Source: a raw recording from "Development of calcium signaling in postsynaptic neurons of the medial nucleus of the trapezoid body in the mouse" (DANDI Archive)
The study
The authors image calcium in neurons of the medial nucleus of the trapezoid body (MNTB), an auditory brainstem relay, in slices from mice aged one day to three weeks, spanning hearing onset at about day 12. They give transmitter receptor agonists or trains of electrical stimuli and ask how calcium signalling through these receptors changes with age.

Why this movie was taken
It is one of many agonist recordings, from a male labelled postnatal day 7 (its dates give day 5). The agonist is filed as NMDA, but the file was named AMPA when acquired, so its identity is uncertain. Application time and dose are not stored. Left: widefield GCaMP fluorescence (brighter when calcium rises), not bleach-corrected. Right: dF/F against the first 40 s, roughly bleach-corrected; black is -8.1%, dark grey no change, white +24.2%. Paired light and dark edges there suggest movement, slowly darkening cells may be bleaching, and bands or uniform shifts may be optical. Motion is not corrected. 100 frames, about 6 s apart, 0 to 594.8 s; every second raw frame, pixels binned 4x4. No spatial scale; the picture may be rotated or mirrored.

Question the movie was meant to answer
Does calcium in MNTB neurons at this age change during the agonist recording, and if so when, in which cells and for how long?

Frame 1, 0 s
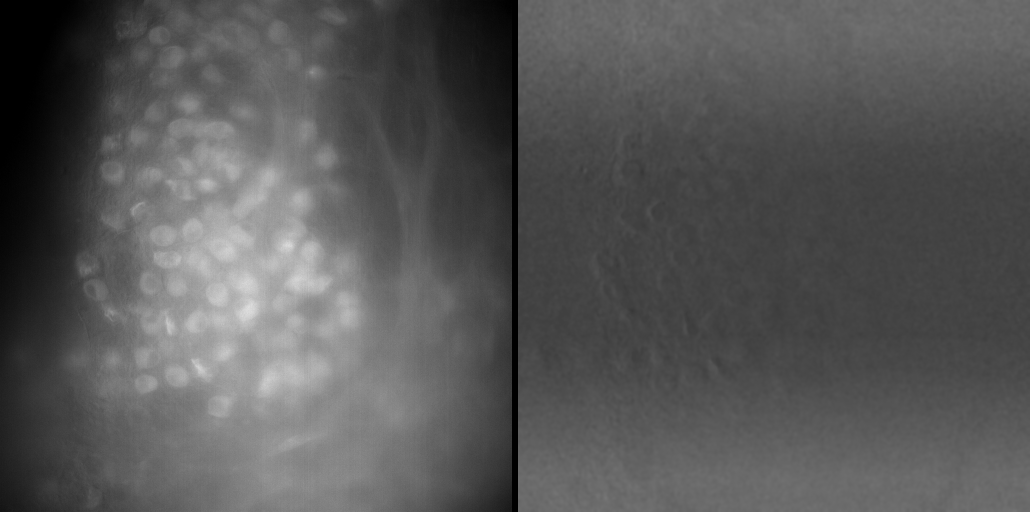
The MNTB is a relay of densely packed, rounded principal neurons, and here dozens of GCaMP-expressing somata form a cluster, some with a brighter rim around a dimmer centre, as expected if the sensor is largely kept out of the nucleus. The faint strands beside the cluster are probably fibre bundles or vessels. In the intact brain, globular bushy cells of the opposite cochlear nucleus excite each principal neuron through the calyx of Held, and the neuron in turn inhibits other auditory nuclei. At postnatal day 5 to 7, before hearing onset, calyces are still maturing and spontaneous cochlear activity normally drives the pathway; a slice lacks that drive.

Applied agonist does not need the calyx, because it can act directly on the receptors of the principal neuron. NMDA receptors would admit calcium directly, once depolarization relieves magnesium block; AMPA receptors would depolarize the cell, opening voltage-gated calcium channels, with some direct entry if calcium-permeable subunits are present. The calcium rise alone may not distinguish them.

The neurons now appear to be at baseline: no soma stands out in dF/F. Resting brightness differs between cells, but expression and focal depth could explain that as readily as calcium. The paired edges suggest slight tissue movement, and the broad bands ignore cell boundaries, so neither indicates signalling.

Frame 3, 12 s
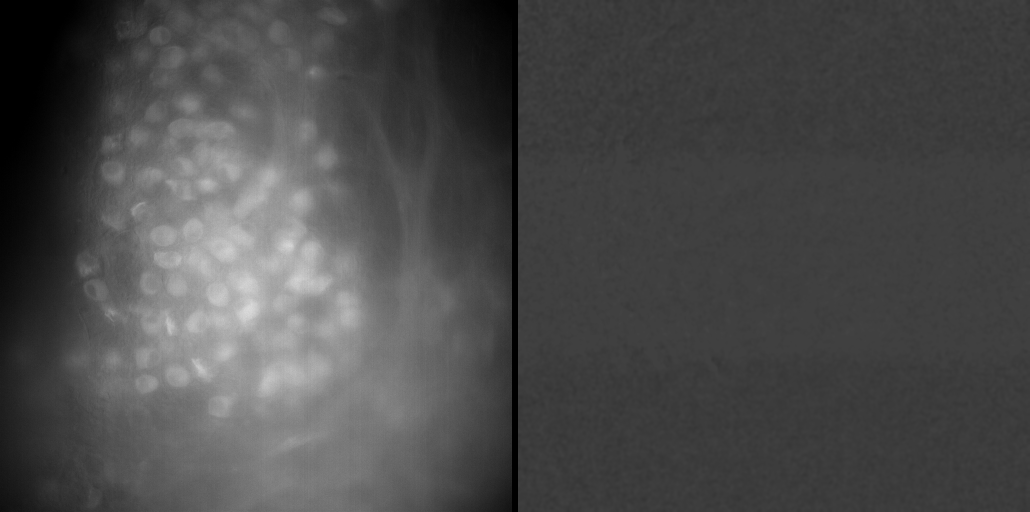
The principal neurons stay at rest: over these 12 s no soma brightens or dims in dF/F apart from its neighbours, so nothing suggests that agonist has yet acted on them. The one large change, the loss of the broad bands, spans cell-rich and cell-poor tissue alike with straight borders, which fits a shift in illumination or readout and not calcium.

The quiet is informative but limited. In vivo, bursts of spontaneous cochlear activity would reach these cells through the calyx at this age; cut off from the cochlea, they probably receive little drive, and pumps and exchangers hold calcium low. One image every 6 s could miss single action potentials or brief bursts, whose GCaMP signals usually fade within a second or two, so silence cannot be claimed. A sustained agonist response should last long enough to be caught. Because these frames also belong to the dF/F reference period, they would partly cancel any steady activity.

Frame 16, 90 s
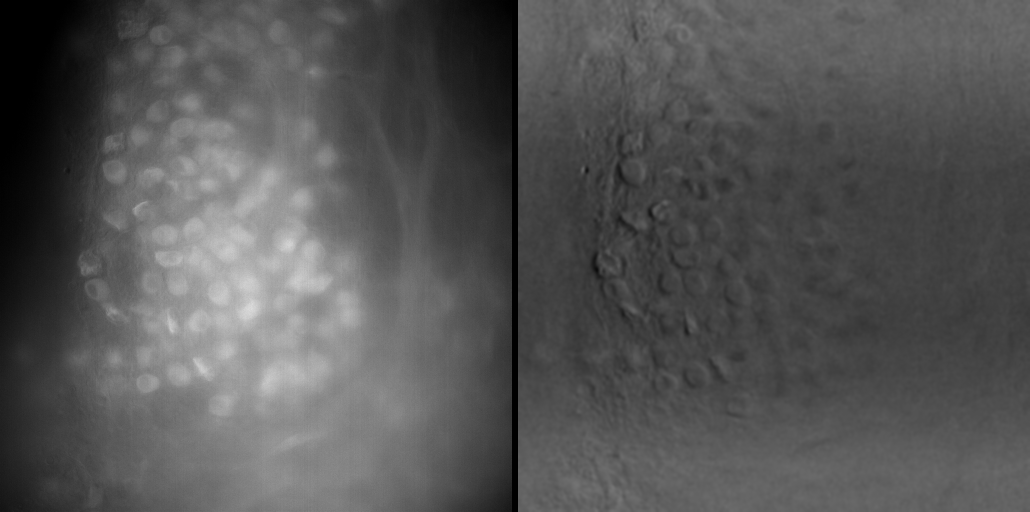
The principal neurons still show no convincing calcium rise. Across 78 s no soma brightens as a whole, either alone or with its neighbours, so a strong agonist response has not begun; a small one could hide beneath the movement.

What develops is mechanical: from about 36 s, paired light and dark edges strengthen steadily around somata and strands alike. The tissue is deforming and not just sliding: the sharply focused near-side flank of the cluster moves inward by about a twentieth of a soma diameter, while the far flank and the strands hardly move. Slice settling or altered bath flow is the likely cause. Agonist-driven ion and water entry can swell neurons, but without an accompanying calcium rise that is only a guess.

Several somata also become slightly darker than the tissue around them. In a few mid-nucleus cells the raw fluorescence softens and fades while a neighbour sharpens, so they are probably leaving focus; bleaching of cell-bound GCaMP may add to it. Falling calcium is a weaker explanation, since resting calcium is already low. The broad bands come and go across cells and cell-poor tissue, so they remain optical.

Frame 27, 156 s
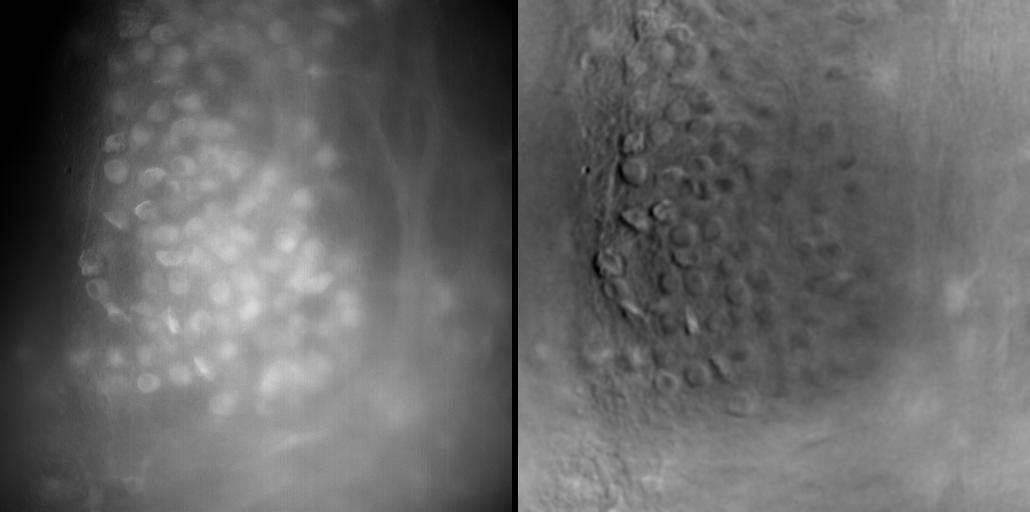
Calcium now appears to rise in tissue around the MNTB, while the principal neurons themselves do not yet clearly respond. They stayed quiet through about 144 s apart from continuing slow movement, which has now carried the near-side flank about a tenth of a soma diameter. By 156 s the tissue flanking the cluster has brightened by roughly 5 to 8% dF/F. Unlike the earlier straight bands, this rise curves around the nucleus, reaches strand-side tissue that the bands never touch, and contains soft, soma-sized patches that also emerge in raw fluorescence, so it is probably the start of an agonist response.

The patches could be blurred neurons of neighbouring auditory nuclei, glia or neuropil lying out of focus, and GCaMP alone cannot identify them. These cells may meet the drug first, carry more of its receptors or depolarize more readily. If the drug is NMDA, MNTB neurons near rest could still be held back by magnesium block. Their bright baseline would also shrink dF/F, so a small rise is not excluded. The onset is rapid, within about 12 s, but its duration is still unknown.

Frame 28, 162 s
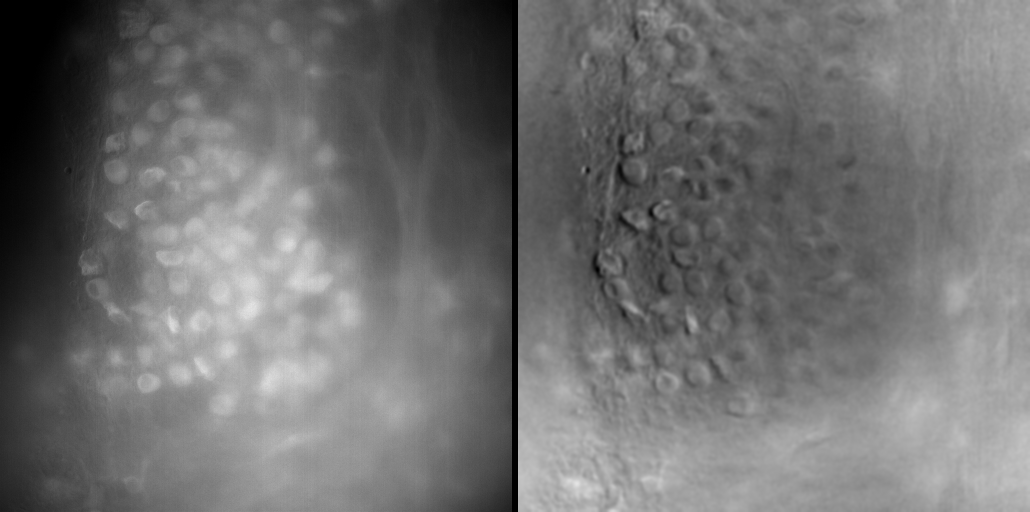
The calcium rise around the MNTB continues and now seems to be reaching the nucleus. The flanking tissue brightens again by a few percent dF/F, and its soft patches keep their positions while growing brighter, as expected if the same cells stay active and not if a band of illumination is passing. Within the cluster, several principal neurons on the side facing this tissue lose their dark outlines. At least one soma-sized patch there and another soma lower in the cluster become lighter than their surroundings, so the first MNTB neurons are probably beginning to respond. The change is small, and scattered light from the active surround could lift the whole edge of the cluster; single somata standing out argue against that being the only cause.

An uneven start could reflect drug arriving first from one side or cells differing in receptors and excitability. Neither the order nor the size tells NMDA from AMPA.

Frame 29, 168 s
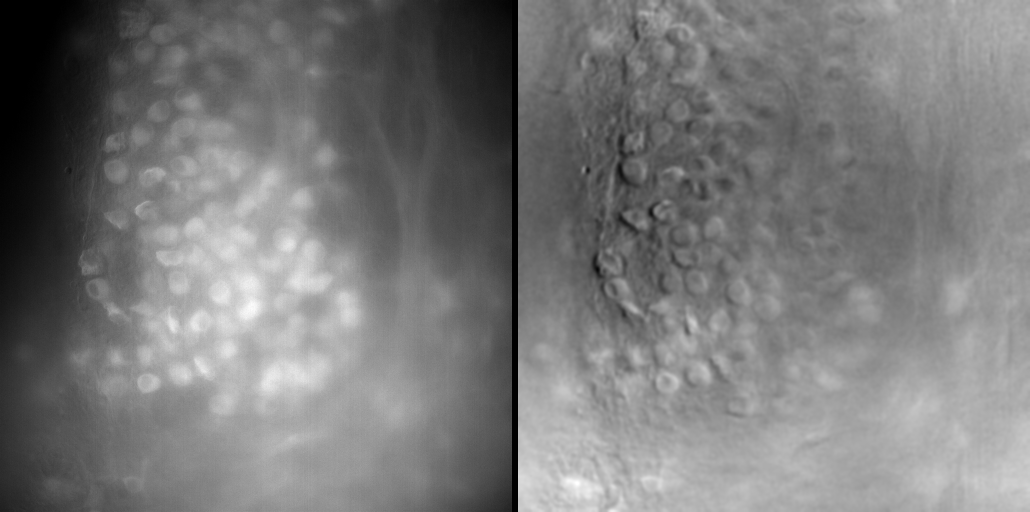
The principal neurons of the MNTB are now responding: within 6 s, many somata in the lower half of the nucleus lighten as whole cells, by very roughly 5% dF/F. Several appear as pale rings around a dimmer centre, as expected if calcium rises in cytoplasm containing GCaMP while the nucleus excludes the sensor. Movement would instead give each cell one light and one dark side, and scattered light would not pick out individual somata, so this strengthens the tentative response noted at 162 s.

Recruitment is uneven. Neurons nearest the already active surround lead, blurred deeper cells on the far lower flank join them, and most upper neurons remain dark or show only edges. MNTB neurons release mainly glycine and GABA, so agonist spreading through the slice probably explains this order better than cell-to-cell excitation. Local transmission cannot be excluded, because GABA can depolarize immature neurons (PMC3807543) and MNTB cells contact one another in the gerbil (PMC4973988). Differences in receptors or magnesium block could add to it. The response is still building.

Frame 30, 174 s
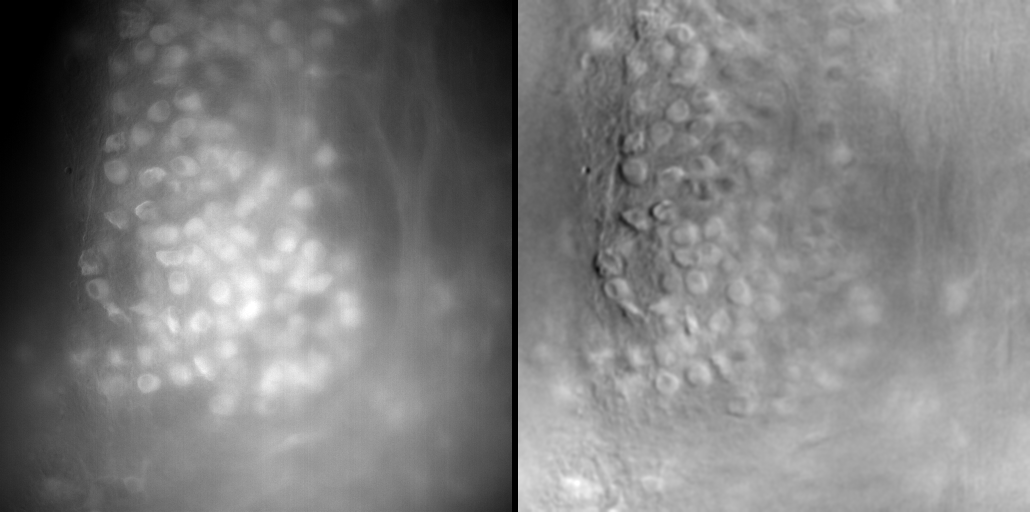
The calcium response now spreads through most of the MNTB. Over these 6 s, principal neurons in the middle and upper nucleus, which at 168 s were mostly dark or showed only edges, lighten as whole somata by about 2 to 6% dF/F. A soft, deeper soma on the far flank also emerges from tissue that stays dark. Such separate somata argue against a uniform optical shift, although much of the general lift between cells could be scattered light or active neuropil.

The first responders near the surrounding tissue change much less, so their rise may be slowing as influx approaches balance with pumping and buffering; one frame cannot establish a plateau. This staggered recruitment still fits agonist spreading across the slice, with differences in receptors or excitability added.

A few mid-nucleus cells look dark beside responding neighbours, but this need not mean that they fail to respond. They were already darker than their surroundings before the response, when their raw images were softening, so loss of focus probably explains the contrast. Their own signal rises by a few percent too, though light scattered from neighbours could supply that.

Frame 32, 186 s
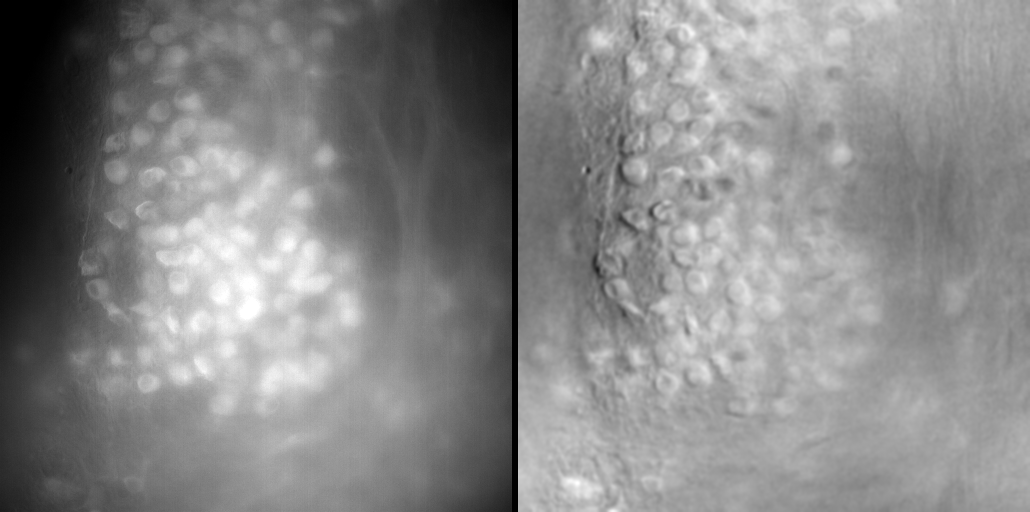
The calcium response is now shifting from the tissue around the MNTB into the nucleus itself. Principal neurons in the mid and upper nucleus, with blurred deeper cells toward the far flank, brighten by 2 to 3% dF/F in each 6 s step, a little faster in the second. Meanwhile the tissue below the cluster and beside it, including a soft soma-like patch among the strands, dims, most of it between 174 and 180 s. Opposite changes argue against a single global shift in light, though a band could contribute to either. The space between somata lightens nearly as much as the cells, probably from neuropil or scattered light.

The surround, which began about 30 s earlier, therefore seems to have passed its peak near 168 to 174 s, as agonist clears, receptors desensitize or pumps overtake influx; the movie cannot tell which. MNTB neurons probably follow with a delay, as drug spreading through the slice would predict. The early lower responders gain less, consistent with slowing. The few dark mid-nucleus cells gain as much total signal as their region and merely keep the contrast deficit they had before the response, so they cannot be called unresponsive.

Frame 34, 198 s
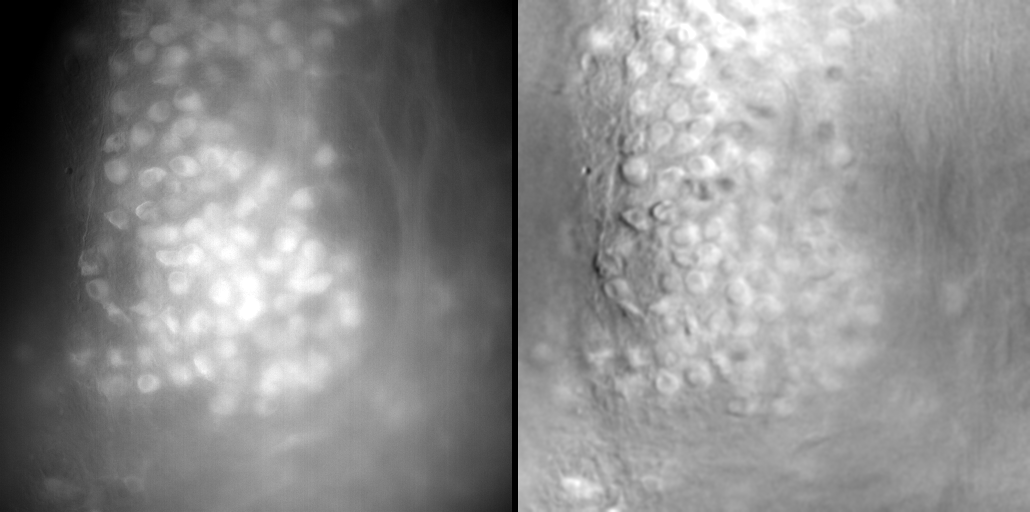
The MNTB response reaches its height while the surrounding tissue recovers. The upper nucleus gains about 3% dF/F between 186 and 192 s and only about 1% more by 198 s, and raw fluorescence between its somata becomes hazier. Much of this lift is diffuse rather than soma-shaped, so deeper neurons, neuropil and scattered light probably contribute along with the focused principal neurons; an optical band could add to it. Lower MNTB neurons peak at about 192 s and then hold or slip slightly, so entry and clearance have come into balance there first.

The tissue below the nucleus and the patch beside the strands drift down slowly, which strengthens the view that they have passed their peak. A separate, blurred soma on the far flank, conspicuous at 186 s, loses its contrast because tissue around it catches up while its own signal levels off, so it probably responded early within its neighbourhood. Neighbours are thus in different phases, perhaps through differences in receptor desensitization, excitability or calcium buffering, as well as agonist arrival. The dark mid-nucleus cells have also gained signal, but out of focus they cannot be separated from the haze around them.

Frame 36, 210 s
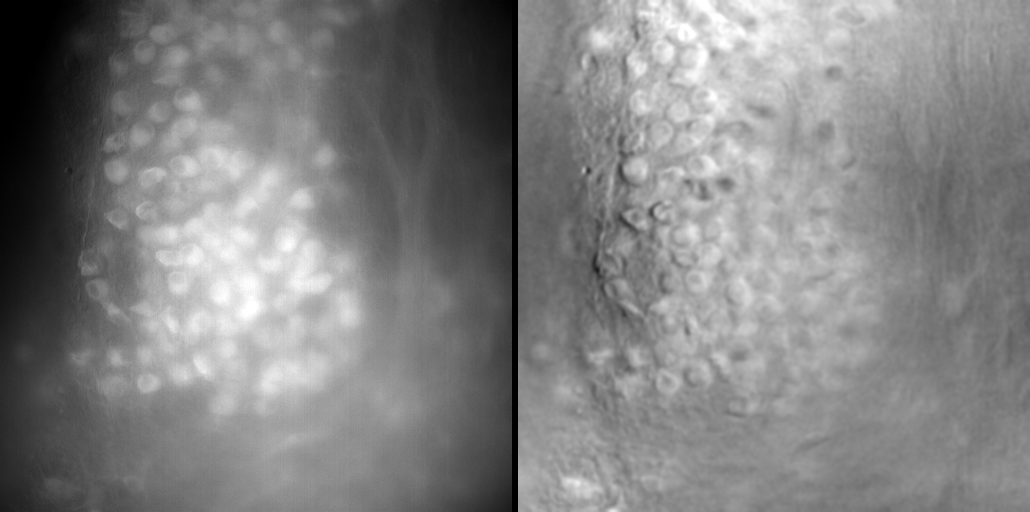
The MNTB response is starting to decay from its lower end and far flank. Principal neurons there, which lightened from about 168 s and were holding at 198 s, lose a few percent dF/F over these 12 s, mostly in the second half. Blurred deeper somata fade toward the level of the tissue around them; one of a pair at the nucleus's lower border nearly disappears, and another on the upper far flank also dims. This loss of contrast for individual cells fits falling calcium better than a passing band, although the neighbouring tissue darkens too and optics may add to the drop.

Sharply focused neurons on the near side still stand out as pale rings, and the upper nucleus stays bright, so calcium remains raised there. Regions that responded earlier thus tend to recover earlier, as expected if agonist spreads and then washes out, with pumps and exchangers overtaking reduced influx. Receptor desensitization could contribute. In the lower neurons the rise lasted roughly 40 s before this decline, far outlasting a single spike's calcium signal.

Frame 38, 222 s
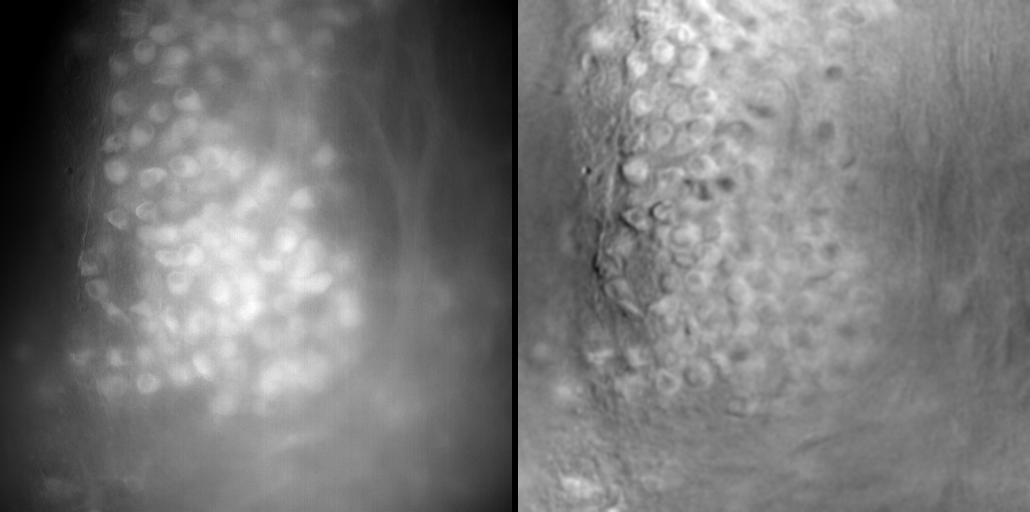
The calcium signal is now falling through the whole MNTB. Over these 12 s principal neurons and the haze around them lose about 2% dF/F in the lower, middle and upper nucleus alike, so recovery is no longer confined to the lower end. Focused neurons at the upper near side still stand out as pale rings because they started from a higher level and their surroundings fall with them. The decline is gradual across both 6 s steps, unlike the faster recruitment, as expected if pumps, exchangers and mitochondria clear calcium against a shrinking influx.

Within the fading region, several blurred somata become darker than the haze around them, one on the far flank progressively so. They may clear calcium faster than their neighbours or have responded less, with fading neuropil and scattered light no longer masking them; but the raw cells there are also softer than at the start, so defocus could darken them just as well, as it probably does the mid-nucleus cells. Pale rings persist beside them.

The surrounding tissue below has lost most of its rise but still falls by about 1.5%. The earlier onset and peak in the lower nucleus still fit agonist spread and washout, though tissue beyond the far flank darkens too, so some of the loss may be optical.

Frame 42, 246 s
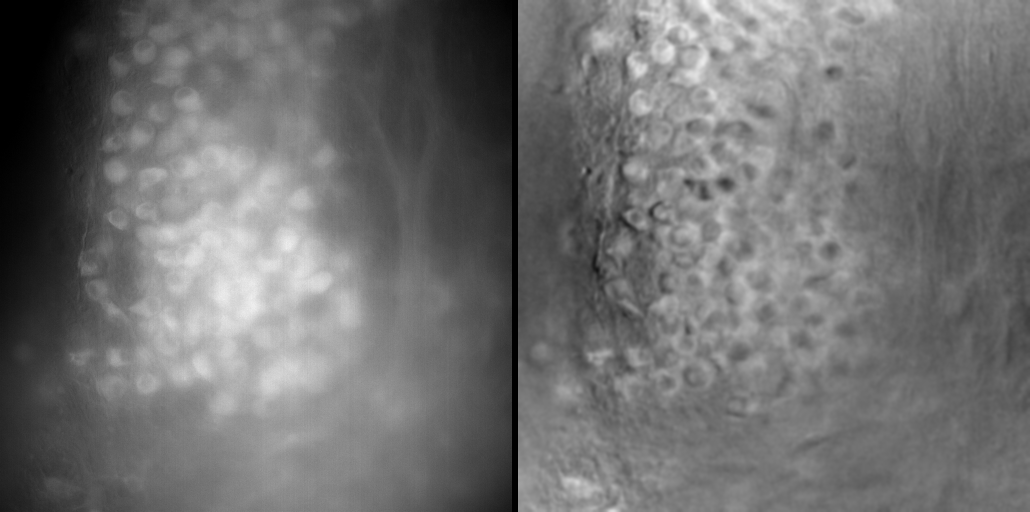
The principal neurons of the mid and lower MNTB are losing their somatic calcium signal faster than the tissue between them, at least in appearance. Over 24 s, many somata change gradually from pale, or level with their surroundings, to darker patches framed by lighter tissue, and raw fluorescence shows less contrast between cell bodies and haze. Upper near-side neurons mostly remain bright, while several just below them fade, leaving light rims around darker centres. Recovery continues, but unevenly between neighbours.

Pumps and exchangers have probably lowered calcium in many somata, while dendrites, other neuropil or deeper cells stay raised and add haze. Yet the raw cells in the middle, lower and far nucleus are also visibly softer than at the start, and a blurred soma spreads its light into the gaps, which by itself makes a dark centre with a pale frame. The tissue is also sliding back from its earlier displacement. Near-side cells stay sharper, so the focus change is probably uneven across the slice and not absent. The darkest somata therefore need not have calcium below rest; bleaching or swelling could add to the loss.

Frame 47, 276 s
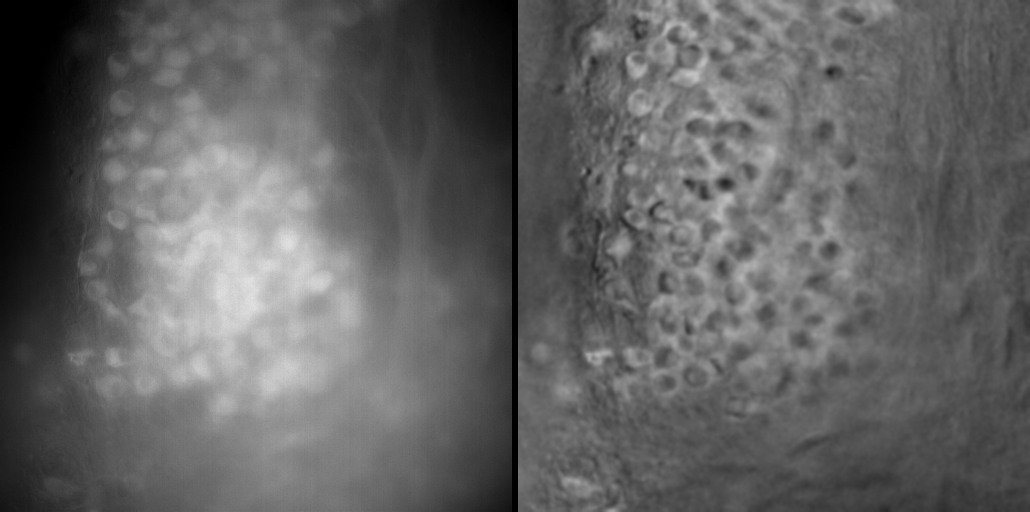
The upper near-side neurons, the last to stay clearly pale, are now losing their signal together with their focus. Several pale somata fade gradually from about 246 s, becoming dark centres with thin light rims, and in raw fluorescence the same cells soften while other outlines come into view beside them. A focused soma farther down this edge fades over the same period. The abrupt extra dimming at 276 s is confined to the upper and lower ends of the field, cells and cell-poor tissue alike, so it is optical and exaggerates the loss in the upper neurons. Neighbours that remain pale rings or patches show that the change differs from cell to cell, but depth could cause that as readily as calcium.

Upper neurons have nevertheless fallen to about half of their peak, roughly 85 to 95 s after they reached half of their rise. Agonist lingering or slower clearance would explain a late decline, but the timing is blurred by the focus change.

In the middle and lower nucleus, somata that had responded keep darkening while the tissue between them stays pale, consistent with neuropil or deeper cells recovering later, or with somatic light blurring into the gaps. Falling calcium returns a cell only to baseline; darkness beyond that would need defocus, bleaching, acidification or swelling. Since responders now darken too, the earlier dark cells cannot safely be called non-responders.

